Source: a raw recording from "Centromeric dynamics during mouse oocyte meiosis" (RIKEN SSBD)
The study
Confocal time-lapses of mouse oocytes on SUMO, PIAS ligases, Sgo2 and PP2A at centromeres, and on centromeric cohesion.

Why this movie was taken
It is one of several recordings of oocytes expressing mNeonGreen-PIAS(dn)-Rec8f-CENP-C, a dominant-negative PIAS tethered to kinetochores through what is, by its name, a cleavable Rec8 fragment. A companion set uses a version named non-cleavable (nc). Left panel: fluorescence, a maximum projection of 10 planes 2.6 µm apart; green is mNeonGreen on the fusion, magenta is H2B-mCherry (chromosomes). Right panel: transmitted light, middle plane only. 0.119 µm per pixel, field 30 µm. 147 frames about 6.02 min apart, 0 to 879 min; 9 are missing and black. The stage at the first frame is not recorded. Jumps of the whole field are probably the microscope re-centring. Images are smoothed, gamma 0.8, with fixed contrast per channel, so a weak channel may show mostly background; bleaching is uncorrected. The projection hides depth. The recording was not chosen for what it shows and may be uneventful.

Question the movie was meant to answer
Where is the tethered fusion over time, and how do the chromosomes behave in an oocyte expressing it?

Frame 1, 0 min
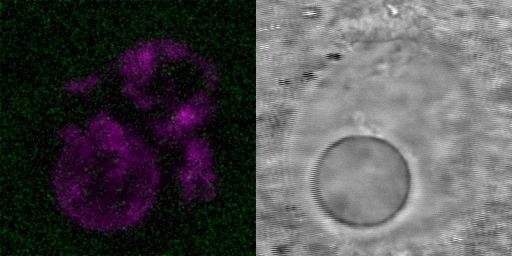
The oocyte is still in prophase I arrest, with its nucleus, the germinal vesicle, intact. Transmitted light shows a smooth nuclear outline roughly 20 µm across, enclosing one large, dense nucleolus about 11 µm wide. H2B-mCherry marks bivalents that have not condensed into separate bodies: chromatin wraps the nucleolus as a shell, with other diffuse masses elsewhere in the nucleus. One mass curves around a dark space, perhaps a second nucleolus outside the middle plane. Chromatin surrounding the nucleolus is typical of full-grown, competent mouse oocytes.

On release from arrest, Cdk1 activation normally dissolves the envelope and nucleolus, bivalents condense, and a spindle aligns them over several hours. At anaphase I, separase cleaves Rec8 along the arms, while Sgo2-PP2A protects centromeric Rec8 so that sister chromatids stay paired until meiosis II.

Here CENP-C should carry dominant-negative PIAS to kinetochores, probably to block SUMO ligation there, and the Rec8 fragment should let separase release it if that copy is not protected. At present the mNeonGreen signal is mostly background-like speckle with no convincing centromere foci, so the fusion is either scarce or not yet concentrated enough to detect. Its effect cannot be judged yet.

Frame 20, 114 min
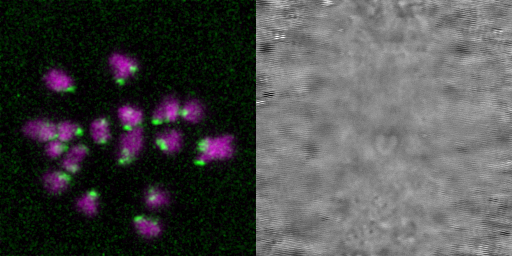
The oocyte has resumed meiosis and is building its first spindle. By 6 min the nuclear outline and the large nucleolus are already gone, so release from arrest was imminent at the start, with Cdk1 probably already rising. The H2B-mCherry chromatin drew into thick clumps, was resolving into separate bodies by 36 min, and by 60-114 min formed compact bivalents, roughly 16-18 countable in projection against the expected 20.

The fusion follows envelope breakdown: it is still undetectable at 6 min, appears on centromeres at 12 min, first as clusters, and brightens until about 40 min, then often as two foci per bivalent, as expected for paired homologous kinetochores. Companion oocytes that kept their nucleus longer likewise showed no foci until it broke down. Breakdown therefore probably gives a cytoplasmic pool access, or CENP-C binding strengthens on M-phase entry; continuing expression alone explains the timing less well.

Many bivalents now spread outward with their centromeres facing inward, as in other mouse oocytes where microtubules push arms outward during early prometaphase. Spindle microtubules are unlabelled here. The fusion persists, consistent with inactive separase, and bivalents show no obvious splitting.

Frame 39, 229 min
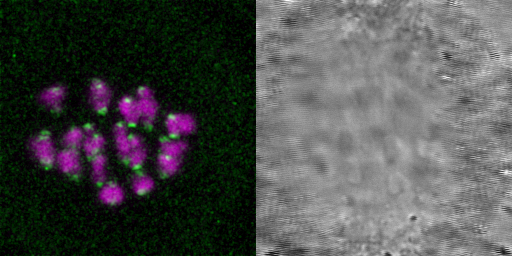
The spindle has probably become bipolar, and many bivalents are now pulled between its poles. At 114 min centromeres mostly faced inward. A central bivalent was stretched with fusion foci at opposite ends by 151 min, and by 193-211 min several lay nearly parallel in this state. Their shared direction suggests the axis of the unlabelled spindle. Homologous kinetochores pulling apart against intact arm cohesion would produce this shape, so the kinetochores carrying the fusion can evidently still attach and bear force.

Congression lagged behind this stretching. Bivalents were still spread over roughly 22 µm along the axis at 193 min, then gathered to about 15 µm by 229 min, still without a plate. Slow alignment is normal in mouse oocytes, so it is no clear sign of a PIAS effect.

Fusion foci persist but look somewhat fainter, possibly from bleaching or from dispersal under tension. Without homolog separation, separase cleavage is unlikely to explain it.

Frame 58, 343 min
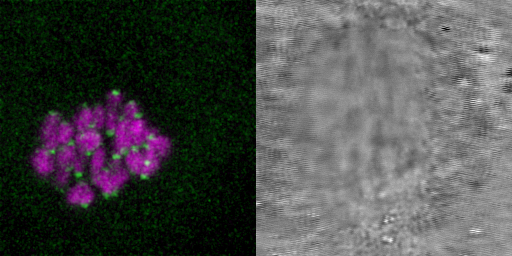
The bivalents remain in prometaphase, still under tension on a probably bipolar spindle but not settling into a metaphase plate. Stretched bivalents with fusion foci at opposite ends keep appearing along the same axis, clearly around 265 and 325 min. Between these times their neighbours change position and the cluster opens and closes, so attachments are probably still being adjusted. By 343 min the chromosomes pack more tightly sideways, about 16 µm across instead of 20, but still span roughly 14 µm along the axis, little less than at 229 min. Faint streaks in the granule-poor zone, parallel to that axis, may be spindle fibres.

About 5.5 h after envelope breakdown, many mouse oocytes have a plate or nearly so. Slow alignment could reflect impaired kinetochore SUMOylation, but also imaging stress, overexpression or spindle tilt hidden by projection.

The fusion persists as discrete foci that keep dimming slowly, the brightest losing roughly a further 15% since 229 min. Foci of the non-cleavable version fade in the same gradual way before anaphase, so bleaching or slow loss from kinetochores explains this better than cleavage. With no homolog separation visible, separase is probably still inhibited.

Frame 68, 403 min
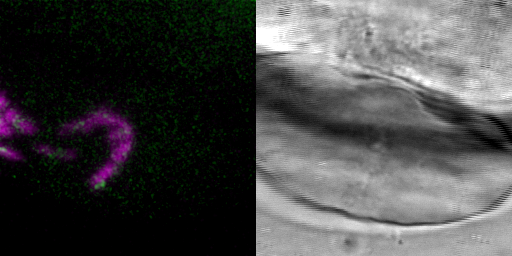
The oocyte has entered anaphase I and budded out what is probably its first polar body. By 355 min the chromosomes had stretched from 14 to about 20 µm along the spindle axis, with many fusion foci at the outward-facing ends. By 361 min they formed two well-separated sets, one near a bulging cortex. Separation this fast implies that separase cut arm cohesin, so the fusion did not block anaphase, although I saw no tidy plate beforehand. Checkpoint signalling was either satisfied or too weak to hold.

The bulge is distinct by 373 min, with one set inside and a cleft toward the oocyte; the other set is out of view. Fusion foci dim by about a third between 349 and 373 min, persist through 385 min and are faint at 403. Their persistence argues against complete release at anaphase, consistent with Sgo2-PP2A protecting this Rec8 fragment. Foci of the non-cleavable version also dim at anaphase I in companion oocytes, so the dimming is not by itself evidence of cleavage; bleaching, depth and partial cleavage could each contribute.

The polar-body chromosomes then clump, ending as a curved band with a further mass cut off at the edge of the field, so sister cohesion cannot be judged.

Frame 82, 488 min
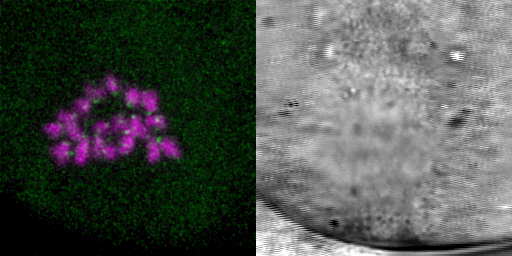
The oocyte has finished expelling its polar body and gone straight into meiosis II, with its retained chromosomes still condensed and no nucleus formed. They enter the edge of the field at 452 min and by 458 min are clear as separate bodies, several of them two-lobed, across the cleft from the polar body. By 488 min, with the field re-centred on them, they form an open arc about 16 µm wide in a granule-poor zone beneath the cortex, probably the meiosis II spindle in prometaphase.

Roughly 17-20 bodies are countable, close to the 20 sister pairs expected and far from 40 single chromatids. Widespread sister separation is therefore unlikely, though a few loose chromatids could be hidden.

Weak fusion foci mark many of them, often on the inward side. Some fusion thus survived separase at anaphase I, as centromeric protection predicts; partial cleavage or fresh loading remain possible. Foci are about as weak in meiosis II with the non-cleavable version, so their weakness does not show cleavage.

The polar-body chromosomes stay mostly fused: a large mass remains compact, while the looser arc beside it breaks into a few bodies by 452 min.

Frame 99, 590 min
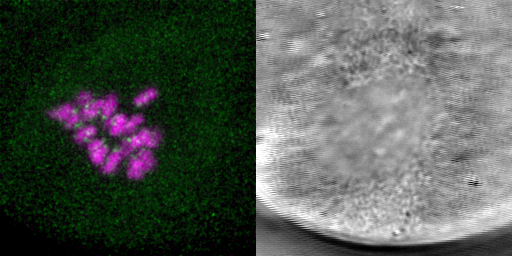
The oocyte is still in meiosis II prometaphase, shuffling its chromosomes without assembling a stable metaphase plate. The open arc of 488 min fills in, spreads again around 542-554 min, parts into loose groups at 572 min, then tightens by 590 min into a ragged oblique band with at least one outlier. Many chromosomes now lie roughly across that band, and faint streaks in the granule-poor zone run the same way, so a bipolar spindle may be starting to align them. That is tentative, because neighbouring frames show equally large rearrangements.

Sister cohesion appears to hold: about 18-20 bodies can be counted at 524 min, and later lower counts fit overlap. Weak fusion foci persist, some within two-lobed bodies, as expected for chromatids joined only near their centromeres after arm cohesin is lost.

Nearly four hours after anaphase I, alignment looks slow. Impaired kinetochore SUMOylation could contribute, but so could imaging stress, overexpression or a tilted spindle.

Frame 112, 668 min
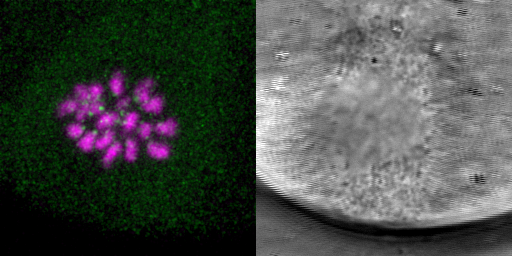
The oocyte remains in meiosis II without a second anaphase, and its chromosomes have lost the band-like arrangement they briefly approached. At 602 min they gather into a tighter oblique band, many lying across it and parallel to faint streaks in the granule-poor zone, supporting a bipolar spindle. From 626 min the cluster loosens, and by 668 min it is a rounded rosette about 14 by 12 µm, with many outer chromosomes pointing outward and several fusion foci toward the interior.

The streaks fade as the rosette forms, so the spindle has probably tilted toward the viewing axis, showing a plate nearly end-on. Weakened bipolarity or a return to a prometaphase-like arrangement would look similar, so apparent misalignment here is weak evidence for a PIAS effect.

Roughly 18-20 bodies are now well resolved, strengthening the case that sister cohesion holds. Weak fusion foci persist, consistent with separase still being restrained, as in unfertilised eggs.

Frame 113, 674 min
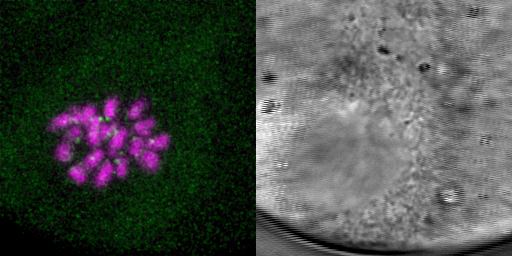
The oocyte keeps its meiosis II chromosomes in the same rosette, still about 14 by 11 µm, with no second anaphase. The cortex and chromosomes shifted together by nearly 3 µm, so this is movement of the oocyte or the field rather than spindle migration toward the cortex.

Within the rosette, chromosomes make only small local adjustments. Those on one side draw into a short curved row, while most of the outer ones keep their places and still point outward. That relative stability over 6 min fits an organised plate seen nearly end-on a little better than chromosomes scattering from a failing spindle, but one interval cannot decide it.

Roughly 17-19 bodies remain countable, so widespread sister separation is still unlikely. Weak fusion foci persist, several at inward chromosome ends. Two lie about 0.7 µm apart beside one outer chromosome, possibly its sister centromeres, though projection could also bring unrelated foci together.

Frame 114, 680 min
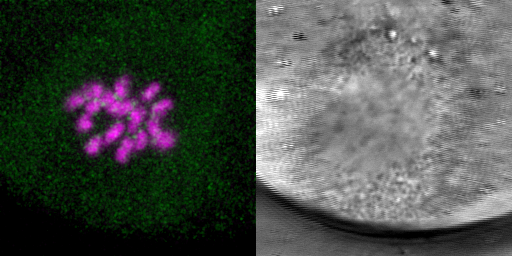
The oocyte stays in meiosis II with its rosette in place and no second anaphase, while a few chromosomes rearrange inside it. The rosette and cortex moved back together by 2-3 µm, reversing the previous shift, so this is repositioning of the oocyte or field and not spindle migration.

Most outer chromosomes keep their relative places, but several inner ones turn and close up into a chain continuous with the curved row seen at 674 min, leaving a more open gap beside them. On the opposite side, one outer chromosome is no longer separate, probably drawn in or overlapping its neighbours. The whole set is slightly tighter, about 13 by 10 µm. Such local reshuffling suggests that kinetochore attachments remain dynamic. The granule-poor zone shows no clear streaks, still compatible with a spindle viewed nearly end-on.

About 16-18 bodies are countable, the lower figure fitting overlap, so widespread sister separation remains unlikely. Weak fusion foci persist, mostly inward. The paired foci noted at 674 min are no longer distinct, so their reading as sister centromeres gains no support.

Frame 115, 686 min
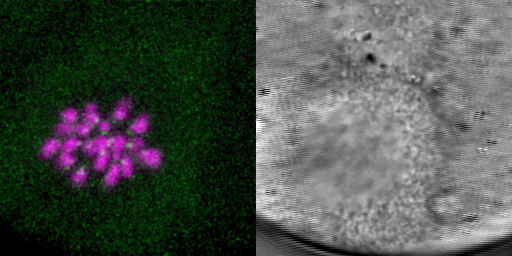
The oocyte is still in meiosis II with its sisters together, but its chromosomes have spread apart again. The chain that had closed up by 680 min breaks into separate bodies, opening a gap within that half of the rosette, which is now about 14.5 by 10.5 µm. The opposite half nearly keeps its pattern once the shared 2-3 µm shift with the cortex is discounted. Such uneven, reversible movement suggests that kinetochores are still adjusting attachments rather than sisters parting at anaphase. It slightly weakens the case for a settled plate seen end-on.

About 19-20 bodies are now countable, so the lower count at 680 min was probably overlap, and widespread loss of sister cohesion remains unlikely.

Fusion foci are weak but a little clearer, several at the inward ends of outward-pointing chromosomes. This fits mouse telocentric chromosomes, whose centromeres stay with the spindle while their arms splay outward. Some fusion therefore remains at centromeres, consistent with restrained separase.

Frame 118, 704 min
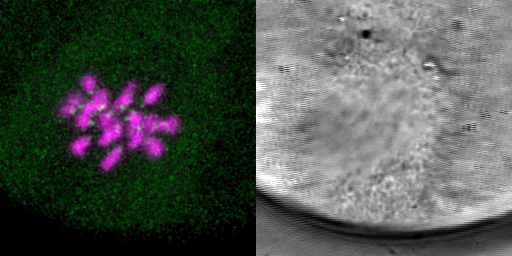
The oocyte remains in meiosis II without anaphase, while its chromosomes regain some shared orientation. From 692 min outer chromosomes become more distinctly rod-shaped, and by 704 min several on opposite sides of the cluster lie nearly parallel. Streaks in the granule-poor zone stay faint and intermittent, weaker at 698 min and no clearer at 704 than at 686-692 min, and lie 20-30 degrees from the rods. They are thus weak evidence that a bipolar spindle is turning back toward the image plane. Arms splaying radially would also align on opposite sides, and chromosomes at one end still point another way.

The set still measures about 14 by 11 µm and has formed no plate. Inner chromosomes draw into short chains, leaving roughly 16-18 countable bodies; overlap explains the drop from 686 min, and no sister sets move apart.

Weak fusion foci persist, including at the inward ends of rods near the cluster's edge. Centromeres facing inward with arms outward fit arms pushed out from the spindle better than centromeres drawn toward separating poles. Cohesion holds, consistent with restrained separase.

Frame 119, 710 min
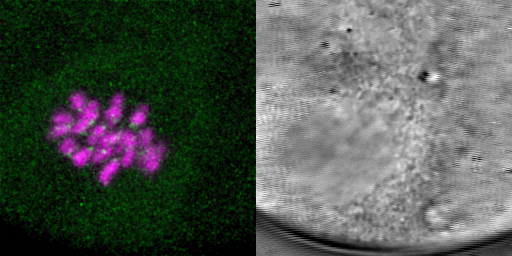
The oocyte holds its meiosis II arrest, with sisters still together and chromosomes still unaligned, although the set is reorganising into a broader oblique band. Apart from a roughly 2 µm shift shared with the cortex, chromosomes along one side slide by about 1 µm relative to those opposite. A row that had projected from the cluster also folds in beside its neighbour. The band spans about 14 µm and is still near 10 µm deep, too thick for a compact plate seen edge-on.

Several rods stay parallel across the band. Streaks in the granule-poor zone remain faint and run some 30 degrees from those rods, so spindle orientation is still unclear. Weak fusion foci mark the inward ends of rods on both sides. Poleward pulling would not readily produce this arrangement; arms pushed outward around an end-on spindle, or weak bipolarity, would.

About 17-19 bodies remain countable, some inner ones better resolved, so cohesion appears intact.

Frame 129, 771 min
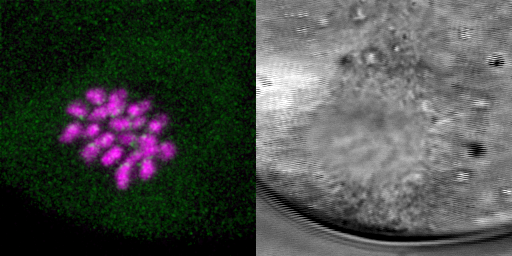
The oocyte stays in meiosis II with sisters joined, its chromosomes turning and regrouping but still not forming a plate. Around 722-728 min a cleft opens between two groups, then bodies bridge it again by 741 min. Anaphase would not reverse this way, so kinetochore attachments are probably being adjusted while cohesion holds.

At 741-753 min many rods lie nearly parallel, roughly matching faint streaks in the granule-poor zone. This fits a bipolar spindle lying at least partly in the image plane. Several of these chromosomes sit far from the middle of the set along that direction, so poor congression remains plausible, although a tilted plate would also look deep in projection. By 771 min the set is a looser rosette, about 13 by 12 µm, with its outer chromosomes less uniformly oriented.

Roughly 19-21 bodies are countable, close to 20 sister pairs. Fusion foci stay weak but present, many inside the set or between adjoining lobes, consistent with some centromere-bound fusion remaining uncleaved. Any PIAS effect on alignment still cannot be isolated without controls.

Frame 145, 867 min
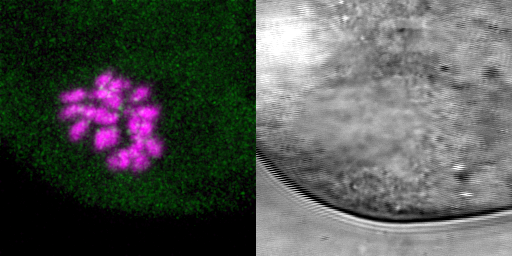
The oocyte remains in meiosis II with its chromosomes condensed and its sisters apparently joined, more than eight hours after anaphase I. This fits the arrest of an unfertilised egg, which in other work depends on Emi2 restraining APC/C and therefore separase.

From 801 to 837 min the chromosomes hold a filled rosette with about 19-21 countable bodies, and several outer rods point outward. A plate seen nearly end-on would look like this, though poor congression is not excluded. By 849 min they crowd together, and by 867 min they part into one group and a curved chain, still about 12 µm across. Overlap probably explains the lower count of about 15-17. Several weak fusion foci border the gap, whereas anaphase centromeres should lead away from it, so regrouping is likelier than sister separation. The gap is new, however, and its fate is unknown.

The chromosomes stay about 5 µm from the nearest visible cortex. Streaks in the granule-poor zone are indistinct by 867 min, leaving spindle orientation unclear. Persistent weak foci still suggest some uncleaved fusion at centromeres.

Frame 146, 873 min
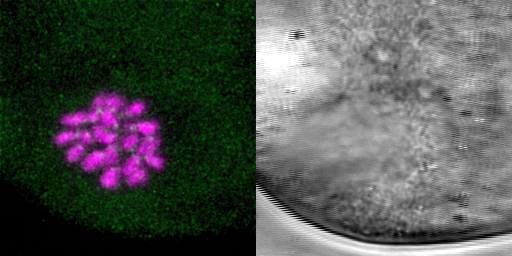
The oocyte remains in meiosis II with its sisters apparently together, and the gap that opened by 867 min has already been bridged. The chromosomes and cortex shift together by nearly 3 µm. Beyond that shared movement, the lower end of the curved chain draws inward by roughly 0.5-1 µm, and separate bodies now lie across the former gap. The set is again a filled rosette, about 13 by 11.5 µm, with outer rods pointing outward. Sisters leaving at anaphase would have moved further apart, so closure within 6 min supports reversible regrouping, probably through kinetochore attachments still being adjusted or slight spindle rotation.

About 19-20 bodies are countable, confirming that overlap lowered the 867 min count. Weak fusion foci persist between adjoining bodies and at inward ends, consistent with some centromere-bound fusion remaining uncleaved. A plate seen nearly end-on fits this rosette, but incomplete congression does too, so any PIAS effect on alignment remains unresolved.

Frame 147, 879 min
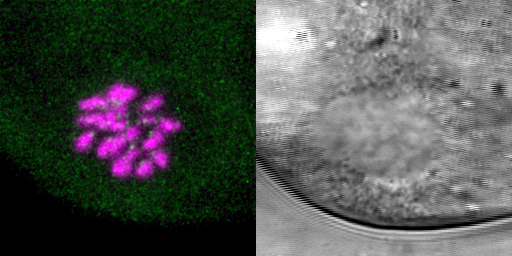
The oocyte ends the recording still in meiosis II, with sisters apparently together and no second anaphase. Apart from a shift of about 2 µm shared with the cortex, two rods on one flank slide inward by roughly 1 µm and close up with inner neighbours, while a narrow cleft opens beside them. This is the small, reversible regrouping seen before, probably from kinetochore attachments still being adjusted. Roughly 17-19 bodies are countable, the drop fitting overlap.

The granule-poor zone is now a mottled oval without clear streaks, barely wider than the 12.5 by 11 µm chromosome set. This favours a spindle viewed nearly end-on, although transmitted light shows only one plane: in another oocyte with this construct, a similar rosette over a round clear zone became a narrow band within about 25 min, as if a plate had turned edge-on.

Two fusion foci stand out, one between central bodies and one at a rod's inward end. Some fusion therefore remains at centromeres nearly nine hours after anaphase I, as protection or reloading would allow. The oocyte thus completed meiosis I while carrying it; any effect on alignment needs controls.

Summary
Meiosis I separates homologs when separase cuts arm Rec8; protected centromeric Rec8 holds sisters together until meiosis II. This oocyte began at the end of prophase arrest. The nuclear envelope and nucleolus were gone by 6 min and the fusion appeared on centromeres at 12 min. Bivalents had condensed by 60-114 min, and from about 151 min some were stretched with fusion foci at opposite ends, as expected for homologous kinetochores pulled apart on a bipolar spindle. No tidy plate was seen before homologs separated at 355-361 min. A probable polar body was distinct by 373 min; its chromosomes clumped, while those retained came into view at 452-458 min still condensed, with no nucleus formed.

From 488 to 879 min the oocyte stayed in meiosis II. About 17-20 bodies were usually countable, so sisters probably remained joined. They regrouped repeatedly between loose bands and rosettes, without lasting clear alignment or a second anaphase, consistent with the arrest of an unfertilised egg.

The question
The movie answers partly. Localisation is fairly clear: the fusion is undetectable at centromeres at 0-6 min, present from 12 min, brightest by about 40-90 min, and at outward-facing chromosome ends at 355-361 min. Foci fade slowly before anaphase, drop by about a third at 349-373 min, and weak ones remain from 488 to 879 min. Some fusion therefore remains, or is reloaded, after anaphase I. Non-cleavable companions also fade slowly, dim at anaphase I and keep similarly weak foci in meiosis II, so none of this measures cleavage.

Chromosome behaviour is also clear in outline: slow congression, anaphase I without a visible tidy plate, then unsettled meiosis II with sisters apparently joined. Whether PIAS inhibition causes the poor alignment is not answered. A same-day oocyte with this construct formed a compact band before anaphase I, so the construct does not always prevent alignment, and there is no construct-free control.

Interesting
1. Homologs separated although no tidy plate was seen at 343 min, about 5.8 h after envelope breakdown; three companions (two with this construct, one non-cleavable) took about 6.8-7.5 h. In other work the mouse meiosis I checkpoint tolerates a few misaligned bivalents (PMC3898714), so it may have been satisfied, or weakened by the fusion. Moderately sure, because 6-min projections could miss or hide a plate. Test with Mad2 and securin reporters, a control fusion and three-dimensional tracking.

2. Meiosis II chromosomes regrouped for over six hours, and gaps opened and closed (722-741 and 867-873 min). Attachments may be continually corrected, or the spindle may rotate. In one companion a similar rosette became a narrow band within about 25 min, so some apparent misalignment here may be a plate seen end-on. Sure of the movement, unsure of its cause. Test with labelled tubulin, cold-stable fibre assays and Aurora inhibition.

3. Diffuse mNeonGreen-channel signal in the ooplasm rises about 1.6-fold from the hour before anaphase I to 3.5-5 h after it. Separase cleavage would free mNeonGreen-PIAS from CENP-C, but two non-cleavable oocytes also rise, about 1.4 to 1.6-fold, so most of the increase needs no cleavage; continued expression, unbound fusion, autofluorescence or shallower imaging could explain it. Two other cleavable oocytes rose 1.8 to 2-fold, a hint of extra release at most. Low confidence. Test with more oocytes of both versions at matched depth, uninjected oocytes, and a second label on the CENP-C side.

